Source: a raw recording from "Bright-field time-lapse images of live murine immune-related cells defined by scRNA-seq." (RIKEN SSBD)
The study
The depositors filmed single live mouse cells in bright field, then isolated each with an automated cell picker and profiled it by single-cell RNA sequencing, which gave its type. One set covers three cell lines (T cell, leukemia, hematopoietic progenitor), apparently imaged as a mixture (inferred from the file name); the other covers primary CD4+ T, CD8+ T and B cells from blood.

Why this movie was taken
It is one of many recordings pairing a cell's live appearance with its sequencing-defined type; this cell was assigned to the T cell line. No treatment or control is recorded; medium, temperature and substrate are unknown. Greyscale transmitted light, Nikon Ti2-E, 20x objective, one focal plane, no reporter: brightness is optical contrast and depends on focus. 30 frames, 1 min apart, 0 to 29 min. The field is 32 x 32 µm, enlarged 4x (bicubic) from 100 x 100 pixels to 0.08 µm per pixel, so fine detail is limited by the original 0.32 µm pixels. Contrast is fixed; no frames were dropped or averaged. The crop appears re-centred on the cell in each frame, so travel across the dish cannot be read.

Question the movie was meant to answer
What do the outline, size and internal bright-field texture of this cell look like over 29 min, and do they change?

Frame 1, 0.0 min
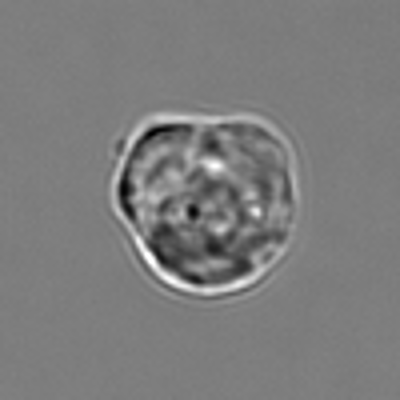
This is a single living mouse cell, later assigned by its transcriptome to a T cell line. A lymphoid cell of this kind is mostly nucleus, wrapped in a thin cytoplasm holding mitochondria, vesicles and lipid droplets. Beneath its plasma membrane lies an actomyosin cortex. In lymphocytes generally, cortical tension rounds the cell, while local actin polymerisation or weakening of the cortex pushes out ruffles, lobes or blebs, often within a minute. The recording asks how much of this remodelling a T-line cell shows over 29 min, with no stimulus recorded.

At the start the cell is about 14 µm across, well above the 6–7 µm typical of resting mouse T cells and fitting a growing, cycling line. Its boundary is continuous and its interior richly structured, so it is probably intact. The cortex is not evenly rounded: one side is flattened with a shallow dip, and a blunt shoulder bulges beside a straighter flank, suggesting uneven tension or gentle protrusion. A tiny body outside the shoulder could be a small protrusion, a vesicle or attached material. Compact granules inside may be lipid droplets or vesicles, but no nuclear border can be traced with confidence, and there is no cleavage furrow or clear uropod.

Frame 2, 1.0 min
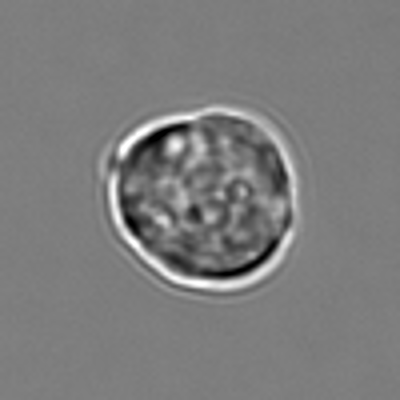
Within a minute the cell reshapes its surface without a clear change in overall size, still about 14 µm across. The bulge that already stood beside the shallow dip spreads over it as a broad, low lobe, so the dip narrows to a small notch against the neighbouring surface. The blunt shoulder draws in where it borders that notch, while the hollow in the straight flank fills by nearly 1 µm, leaving a rounder contour. Probably the actomyosin cortex has redistributed its tension, letting one patch swell by pressure or actin-driven push while others draw in. The lobe contains textured cytoplasm rather than looking clear, so a fresh, organelle-free bleb is less likely. The notch and the tiny outside body lie roughly 10° further counterclockwise than the dip and the body did at the start, so slight turning of the cell may contribute.

Inside, a compact dark granule stays near the centre, but the bright granules are rearranged and a small ring-like body, perhaps a vesicle, appears. Organelle movement, slight rolling of the cell or a focus shift could each contribute, and one-minute sampling cannot separate them. The rim is interrupted near where the tiny outside body sat, so that body may still be attached there.

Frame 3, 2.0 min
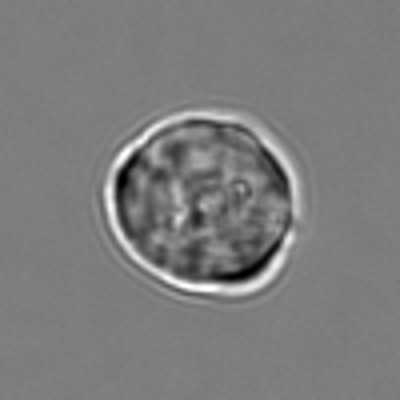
The cell keeps remodelling its cortex, and the bulging patch now lies further round the cell. The notch that bordered the low lobe has been replaced by one about 4–5 µm along the edge, over the formerly smooth shoulder side, while the lobe's far flank has flattened. The lobe may be travelling around the periphery, as in the "circus" movements described in other rounded cells, where cortex weakens ahead of a bulge and reassembles behind it. One interval cannot exclude one bulge subsiding as another rises. Overall size holds, so cytoplasm is probably being redistributed rather than gained.

The central dark granule and the ring-like body keep nearly the same positions, which argues against large rolling of the whole cell. The bright granule beneath the shifting edge is no longer seen, either carried along with cytoplasm or out of focus. The rim on the shoulder side is continuous again, weakening the idea that the tiny outside body remained attached there. A small indentation persists on the opposite flank.

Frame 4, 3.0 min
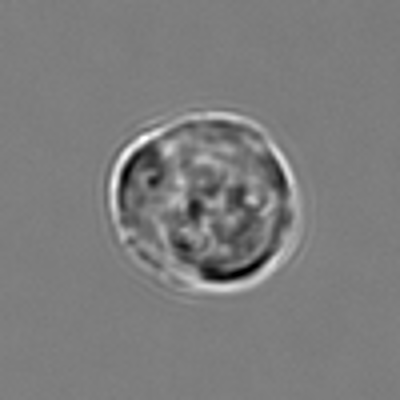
The cell now remodels its surface in two places, while the earlier lobe stops advancing. Its notch has slipped back clockwise by about 2 µm, and the interior texture turns slightly the same way, which weakens the idea of a bulge circling steadily. The indentation on the opposite flank has filled in behind a smooth, faint margin. Between these sites, about 7 µm of formerly sharp edge has become a thin, layered border with little dense material. The cell is probably extending a low ruffle or a shallow bleb there, with membrane lifting from the cortex. A tilted or defocused edge could look similar. Overall size holds, arguing against gross swelling.

Inside, the central dark granule again stays nearly in place, but the ring-like body is now a bright spot beside a dark patch, and compact dark bodies appear near the notch and the layered border. Vesicles or other organelles may have moved into the focal plane, but a focus shift could also reveal them, so new formation cannot be inferred.

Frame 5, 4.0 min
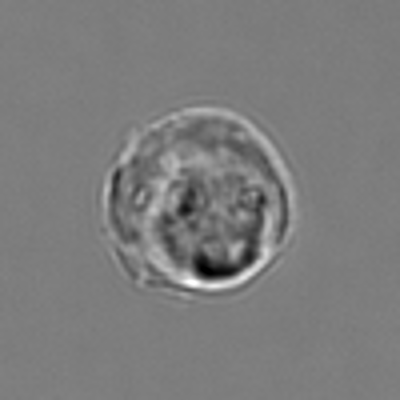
The cell goes on ruffling, and the layered border seen at 3 min has become an angular, thin flap, its corner standing about 2–3 µm beyond the denser cell body. That shape favours an actin-supported ruffle over a shallow bleb, which pressure would normally round out. A second slender fringe now projects where the stalled lobe had its notch, while the surface beside it has rounded. Protrusion is thus probably driven locally at several cortical sites. Overall width stays close to 15 µm, so there is no sign of gross swelling.

On the flank opposite the flap, a pale crescent of cytoplasm now separates the rim from a curved inner border, ending in a small step. This inner curve, continuing around the dense region, may be part of the nuclear edge or the cell body beneath a fold; one focal plane cannot decide. The central dark granule stays nearly in place, but ring-like bodies now appear on both sides of it, perhaps vesicles moving into focus as other granules fade.

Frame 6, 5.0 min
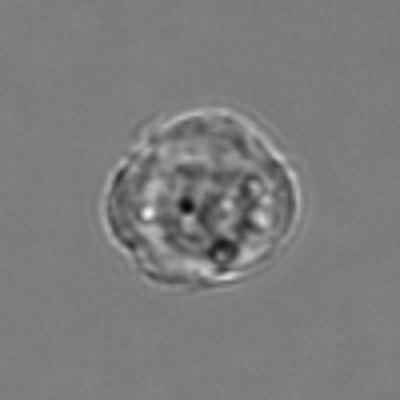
The cell is turning its angular flap into a rounded, low lobe. The projecting corner has gone, and a notch now separates the lobe from the neighbouring flank. Pale, textured material lies where the thin flap met the cell body, so cytoplasm has probably flowed in behind an actin-supported ruffle, though the ruffle could instead have folded back as the edge beside it swelled. The opposite upper flank has flattened into a slight dip, leaving blunt shoulders, which suggests local cortical contraction. The cell is slightly broader than tall, about 15.5 by 14.5 µm, fitting redistribution better than swelling.

The heavy dark crescent inside the lower margin has given way to a ring-like body about 2 µm across, probably a vacuole or large vesicle. The central granule holds its place but looks rounder and sharper, and bright granules appear on both sides. A focus change could explain much of this, so neither vesicle formation nor transport is established.

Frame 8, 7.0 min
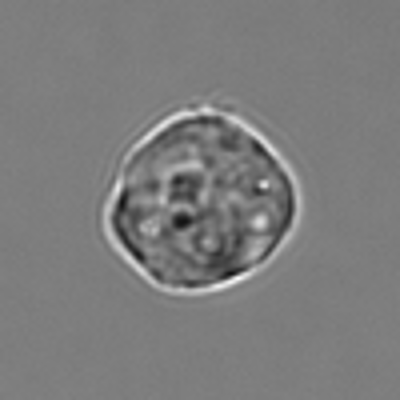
The cell is drawing its surface irregularities back into one continuous, tauter-looking outline. The ragged fringe on the upper flank has smoothed by 6 min, while the low lobe and its notch persist until then and merge into a straight flank by 7 min. The cell now has nearly straight sides joined by blunt corners, so the cortex has probably reassembled beneath the lobe and pulled tight, still unevenly rather than rounding the cell. Its width of about 15.5 µm hardly changes, arguing against swelling. A focus change probably contributes to the stronger rim, but not to the lost notch. A tiny point at the top may be a new protrusion or attached material.

Inside, the central dark granule and the bright granule beside it shift together by about 1 µm, mostly by 6 min, fitting bulk cytoplasmic movement or slight rolling better than independent transport; re-centring could add to it. A dark patch framed by a paler border sharpens above the central granule, possibly nuclear structure or clustered vesicles.

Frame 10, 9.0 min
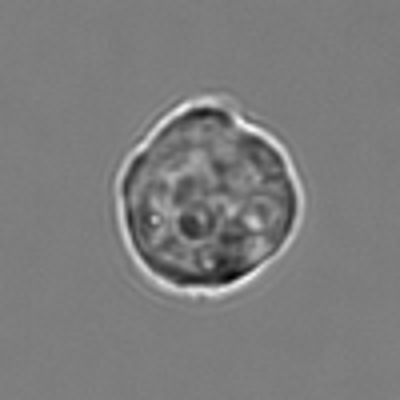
The cell ends its brief taut phase by pushing out a new lobe at the top, where the tiny point stood at 7 min, so that point was probably an early protrusion rather than attached debris. At 8 min the edge there is ragged and interrupted, and by 9 min a rounded lobe, nearly 8 µm wide at its base, stands in its place between two notches. Probably the membrane ruffled or lifted from the cortex first and cytoplasm then filled the patch, as with the earlier flap. The neighbouring flank follows a different course: a smooth pale band about 1 µm thick borders it at 8 min, then gives way to an ordinary sharp edge without bulging. That band therefore ends beside the lobe rather than turning into it, and a tilted edge may explain it as well as a low ruffle. Meanwhile the blunt side corner has drawn in; the cell is now about 15 µm wide and 16 µm tall, again favouring redistribution over swelling.

The compact central granule now lies within, or has been replaced by, a ring-bounded body about 3 µm across. A vacuole or large vesicle coming into focus is likelier than one newly formed, but a nucleolus is not excluded.

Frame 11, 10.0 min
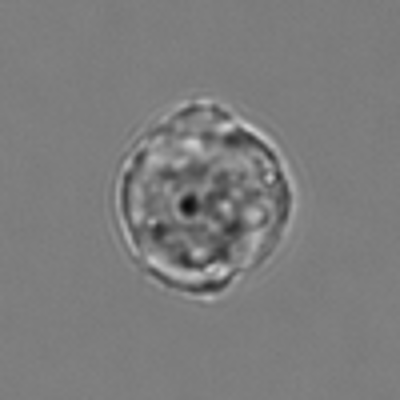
The cell keeps its upper lobe but now also lifts a shallow lobe from the opposite margin, so its cortex is again being remodelled at separate sites. Two notches about 7–8 µm apart bracket the new lobe, and a pale crescent roughly 1 µm thick lies between its edge and the dense cell body. Probably local actin assembly or membrane detachment has raised this patch. Beside it, the flank has become a thin, layered border, perhaps a low ruffle. The upper lobe has narrowed and looks more peaked, as if its base were drawing in. The whole rim has weakened, implying a focus change, so the pale crescent and the cell's slightly narrower width, about 14 µm, are less certain than the notches.

The central granule is compact and dark again, with a pale halo close to where the ring-bounded body lay. That ring was therefore more likely the same refractile body, perhaps a droplet or vesicle, seen at another focus than a new organelle.

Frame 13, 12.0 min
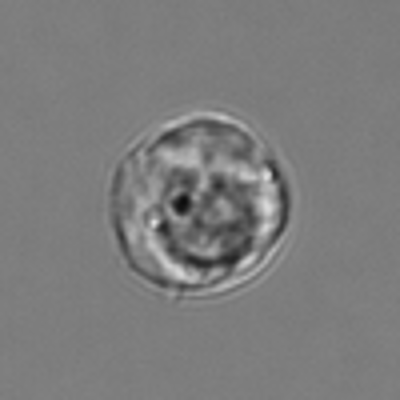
The cell first rounds up, then divides its surface into broad, low bulges again. By 11 min the peaked upper lobe has relaxed into a smooth arc, probably as cortex reassembled beneath it, while one notch of the lower lobe persists. By 12 min that notch has gone, and a low cap 9–10 µm wide spans the top between two new breaks in the outline, beside a swollen flank. The upper lobe has therefore not kept narrowing, as its base seemed to at 10 min. Cell height falls from nearly 16 to about 14.5 µm as width recovers slightly, fitting redistribution rather than swelling.

A dense domain about 8 µm across now stands out, bordered below by a dark arc and a pale zone up to 2–3 µm wide. This may be nucleus within peripheral cytoplasm, though a focus change clearly contributes. The central granule shifts only about 0.5 µm and two bright granules on opposite flanks hold their places, so the surface is remodelling without appreciable rolling of the whole cell.

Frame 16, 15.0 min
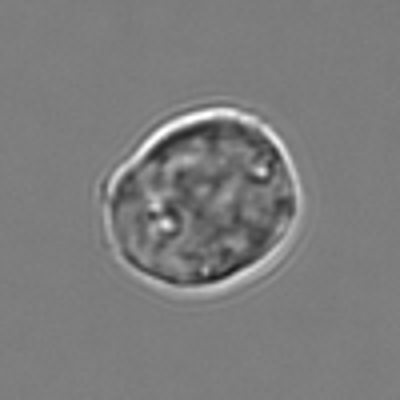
The cell is pulling its surface bulges back into one taut but lopsided contour. The low cap first spreads: its right-hand break is still present at 13 min but has merged into a smooth flank by 14 min. The opposite notch lasts longer, softening by 15 min into a shallow concavity, while the lower-right flank straightens. The cortex has probably reassembled under the bulges and tightened unevenly. The cell is now oval, about 16 by 13.5 µm, which fits shape change better than swelling, and no furrow or settled leading edge appears.

The dense domain nears the lower margin at 13 min, then its dark arc and the pale peripheral zone fade into even texture. Cytoplasm or nucleus may have shifted, but a stronger rim shows that focus changed too, so the nuclear reading remains open. The dark granule persists to 14 min; at 15 min a bright, dark-ringed body lies about 1–1.5 µm away, probably the same refractile body at another focus. The right-hand bright granule holds its place, arguing against large rolling.

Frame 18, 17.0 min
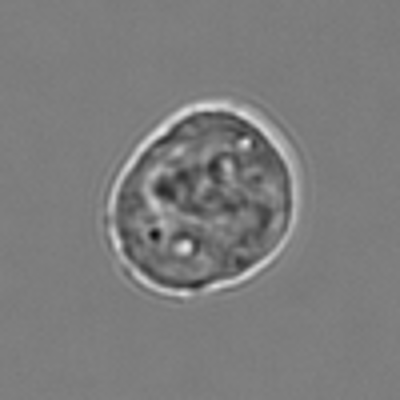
The cell now turns as a unit, so this change is mostly reorientation rather than new protrusion. From 15 to 16 min it draws out a blunt upper-right corner and a shallow lower dip. By 17 min the corner, the dip and granules on opposite flanks have all shifted counterclockwise, the granules by about 2 µm each, which fits roughly 20° of in-plane rotation within a minute. Cortex and contents therefore moved together. Medium flow acting on a loosely attached cell, or the cell's own uneven contraction, could supply the torque. Size stays near 15 µm.

A small, compact dark granule and the larger bright, dark-ringed body are now plainly separate, about 2.6 µm apart, up from about 1.3 µm at 15 min, which suggests local organelle motion or tilt on top of the rotation. The small dark granule need not be the large central one seen until 14 min: at 15 min it lay within about 0.5 µm of where a small bright granule had been, and the bright, ringed body lay nearer the old dark granule. Both bodies may therefore have changed contrast with focus, and their identities across that step stay uncertain. A coarse, dark domain behind a curved pale border may be nuclear, though focus has changed too.

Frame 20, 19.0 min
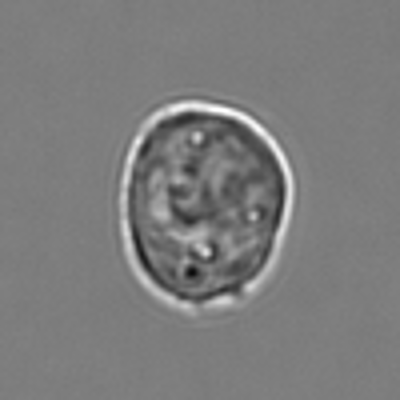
The cell keeps turning counterclockwise, in bursts rather than steadily. It moves only slightly by 18 min, then swings about 35–50° by 19 min. The upper bright granule, the dark granule and a small bright body near the lower-right edge each travel 3–4 µm, yet the distances between dark granule and the other two barely change, which fits near-rigid turning of the whole cell. This uneven pace could come from uneven contraction, a slipping attachment or medium flow. The dark central domain and its pale border turn too, suggesting a cohesive compartment, possibly the nucleus.

The larger bright body behaves differently: its gap from the dark granule grows to about 3 µm, then closes to 1.9 µm, so local organelle movement or tilt adds to the turn.

Meanwhile the cortex draws the cell into an oval of about 16.5 by 13.5 µm, compatible with redistribution at constant volume. A notch and layered rim at the left margin at 18 min, and two breaks about 4 µm apart at the lower margin at 19 min, suggest small ruffles, perhaps one patch carried round.

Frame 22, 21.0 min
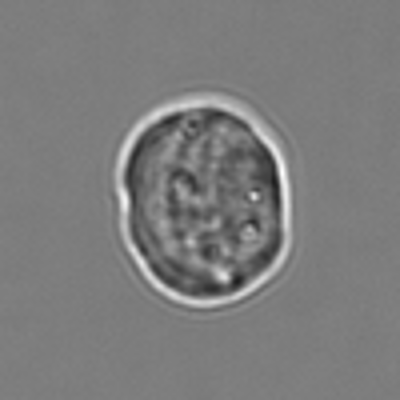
The cell's fast turning has slowed, and cortical reshaping now leads. Its upper granule, dark granule and small bright body near the right flank turn only about 10° counterclockwise in two minutes, against 35–50° in the minute before 19 min.

The larger bright body instead slides about 2 µm each minute toward that flank. Its gap from the dark granule widens from 2 to roughly 3.5 µm, while its gap from the small bright body narrows from 4.8 to 2.8 µm. That supports organelle displacement, though tilt contributes, since the upper and dark granules also defocus.

The two breaks at the lower margin have closed by 20 min, but a smooth, pale fringe about 1 µm thick now borders that end; by 21 min it has gone and a similar fringe lies along the opposite end. A ruffle could flatten as another rises, yet so quick a swap between poles fits the cell tilting or rocking at least as well. The left flank dips inward at both times, while the right flank stays straight and a separate shallow dip forms above it by 21 min, so uneven contraction fits better than a cleavage furrow. Size remains near 13.5 by 16 µm. The dark central domain breaks into finer texture, weakening its reading as a fixed nuclear compartment, although focus changed.

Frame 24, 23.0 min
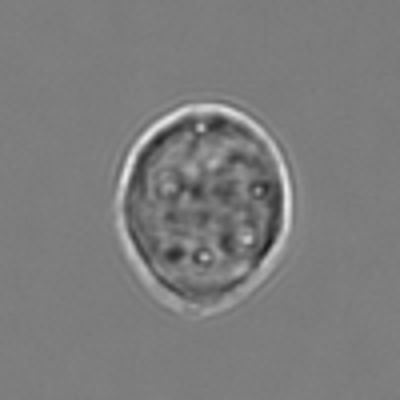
The cell's turning has essentially stopped while its cortex keeps remodelling: granules at opposite ends hold their relative positions to within about 10°, with no further counterclockwise swing. At 22 min the left notch deepens into a break, a smaller break appears at the lower pole and the lower-right flank dips inward. By 23 min the notch and dip have filled in, and the lower end tapers beneath a pale, smooth cap roughly 1–1.5 µm thick. The cell may have lifted a low ruffle or shallow bleb there, starting near the break; but a similar fringe bordered this end at 20 min and the opposite end at 21 min, so tilt of the cell is an equally good explanation for the cap, though less so for the taper. Size holds near 13.5 by 16 µm, again arguing against swelling.

The larger bright body has stopped closing on the small one; their gap stays near 2.7 µm, then widens to 4 µm, so its earlier slide was not sustained. A dark body near the lower pole moves about 2 µm, fitting local organelle movement. The upper and lower granules turn from dark to bright in place, best explained by focus rather than a change in their contents.

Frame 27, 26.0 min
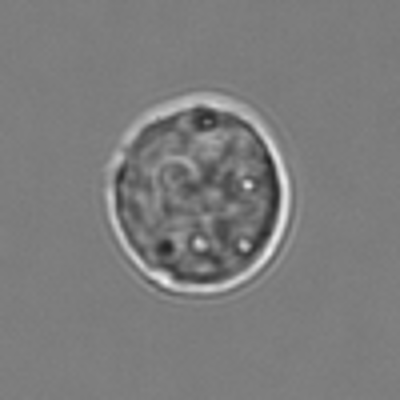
The cell regains a continuous, rounder outline before its edge changes again. By 24 min the pale lower cap has given way to a sharp rim, and by 25 min the outline is continuous, with its lower-left flank filled out. Cortex re-forming beneath a ruffle or shallow bleb could do this within a minute. At 26 min a smooth, pale cap about 1–1.5 µm thick covers the top, while the rim breaks at the left flank and thickens at the lower left. Because such caps have now changed ends several times since 20 min, slight tilting or rocking of the cell is a likelier cause than a fresh ruffle each time, although local actin assembly or membrane detachment remains possible. The break at the left flank is better evidence of local cortical change. The cell ends rounder, about 14 by 15 µm, again without swelling.

The main granules keep their arrangement and only wobble by about 10°, so these edge changes do not require sustained in-plane turning. A pale body left of centre blurs, then is replaced by a curved line about 3 µm across, perhaps a vacuole edge or nuclear fold; focus alone could explain this.

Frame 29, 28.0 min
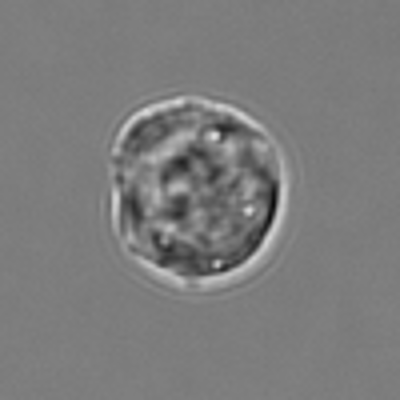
The cell turns again, this time clockwise, while its cortex breaks up into bulges and layered edges. Three bright granules on the right and lower sides barely turn by 27 min, then swing together about 25° by 28 min with their spacing nearly kept, fitting near-rigid rotation. Reversal of the earlier direction argues against one steady internal drive; uneven contraction, a slipping attachment or medium flow remain possible. The upper body does not clearly follow, so local motion or tilt probably contributes.

The upper pale cap has gone by 27 min, when a similar one lies along the opposite margin. This further swap within a minute again favours tilt for these caps, although ruffles remain possible. By 28 min the left flank is flattened and layered below a break, beside a rounded upper-left lobe containing textured cytoplasm, and the lower pole is notched. These changes better support local protrusion and uneven cortical tension. Size stays near 14 by 15 µm. The coarser interior may partly reflect focus.

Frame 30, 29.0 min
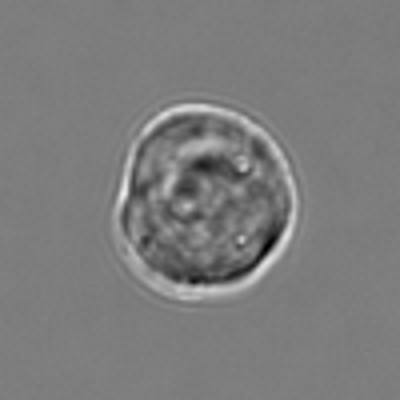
The cell keeps turning clockwise as a unit while its cortex draws the broken margin into a smoother outline. Its two clearest granules, upper and right-hand, both swing about 25–30° around the cell centre, and their spacing changes only from about 6.6 to 6.1 µm. The upper body therefore does follow this time, strengthening the 28 min reading of near-rigid rotation. The pale internal band and the dark patch beneath it travel with them, suggesting a cohesive compartment, possibly nuclear, though no envelope is resolved.

The layered left flank has become a smooth, straight side ending in a shallow notch, roughly where rotation would carry it; probably the cortex tightened there too. The lower pole notch has given way to a broad, pale border that could be a ruffle or tilted edge.

Size stays near 14.5 by 15.5 µm. Across 29 min, this cell repeatedly remodelled its surface and reorganised its visible texture without clear swelling, division or lasting polarity, although focus contributed to the texture changes.

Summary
A T-line cell is probably kept in shape by an actomyosin cortex that tightens and yields locally around a large nucleus and thin cytoplasm. Here the cell remodelled its outline throughout, usually within one or two minutes. A lopsided contour (0 min) gave way to lobes and a thin angular flap (3–4 min), which rounded into a lobe (5 min) and smoothed (7 min). Further lobes rose and subsided at 9–15 min, with an oval, dented phase at 19–23 min. Pale caps changed ends repeatedly between 20 and 27 min; tilt of the cell explains this swapping at least as well as ruffles do.

The cell also turned: counterclockwise in bursts at 16–19 min (about 20°, 5° and 40° in successive minutes), almost stopping by 23 min, then clockwise at 27–29 min by about 25° per minute. Granules mostly kept their spacing during fast turns, but one bright body moved relative to the others at 19–21 min. No division, gross swelling, rupture or lasting front and rear appeared. The actin and myosin roles are inferred, since neither was labelled.

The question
The movie answers this partly. Outline is answered clearly: the cell stayed roughly round to oval, but its lobes, dents and edge layers changed repeatedly (compare 0, 4, 12, 21 and 29 min). Size is answered moderately well: measured along the same bright rim, the cell was about 14 by 15 µm at 0 min, 13.5 by 16 µm at 21 min and 14 by 15 µm at 29 min, so it lengthened and rounded again with only a few per cent change in outlined area. That shows no gross swelling, but one plane cannot give volume, and when the rim weakens with focus (10–14 min) the edge is too uncertain to read small changes. Internal texture is answered least well: it was granular throughout and changed often, but focus, tilt and rotation changed it too, and some granules switched between dark and bright in place. The nucleus was never securely outlined, and one cell cannot define its type.

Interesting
1. The cell turned in bursts and reversed direction. This could reflect uneven contraction around a slipping attachment, or simply medium flow. I am fairly sure of the in-plane turning and unsure of its cause. Tracking neighbouring cells and beads would test flow; blebbistatin or a non-adhesive surface would test contraction and attachment.

2. The thin flap at 4 min became a thicker, textured lobe by 5 min. An actin-supported ruffle may have filled with cytoplasm, or folded back beside a swelling edge. I am moderately sure of the shape change, but weakly of the mechanism. In primary mouse T cells, partial loss of Arp3 replaces lamellipodia with balloon-like blebs (PMC7028084), so the two kinds of protrusion can be separated. Seconds-scale three-dimensional imaging of F-actin and membrane, with Arp2/3 or myosin inhibition, would do so here.

3. The larger bright body slid about 2 µm per minute toward the right flank at 19–21 min, then stopped approaching its neighbour. This could be microtubule-based transport, cytoplasmic flow or tilt. I am moderately sure it moved relative to other granules. Lipid-droplet or lysosome dyes in z-stacks, with and without nocodazole, would test this.

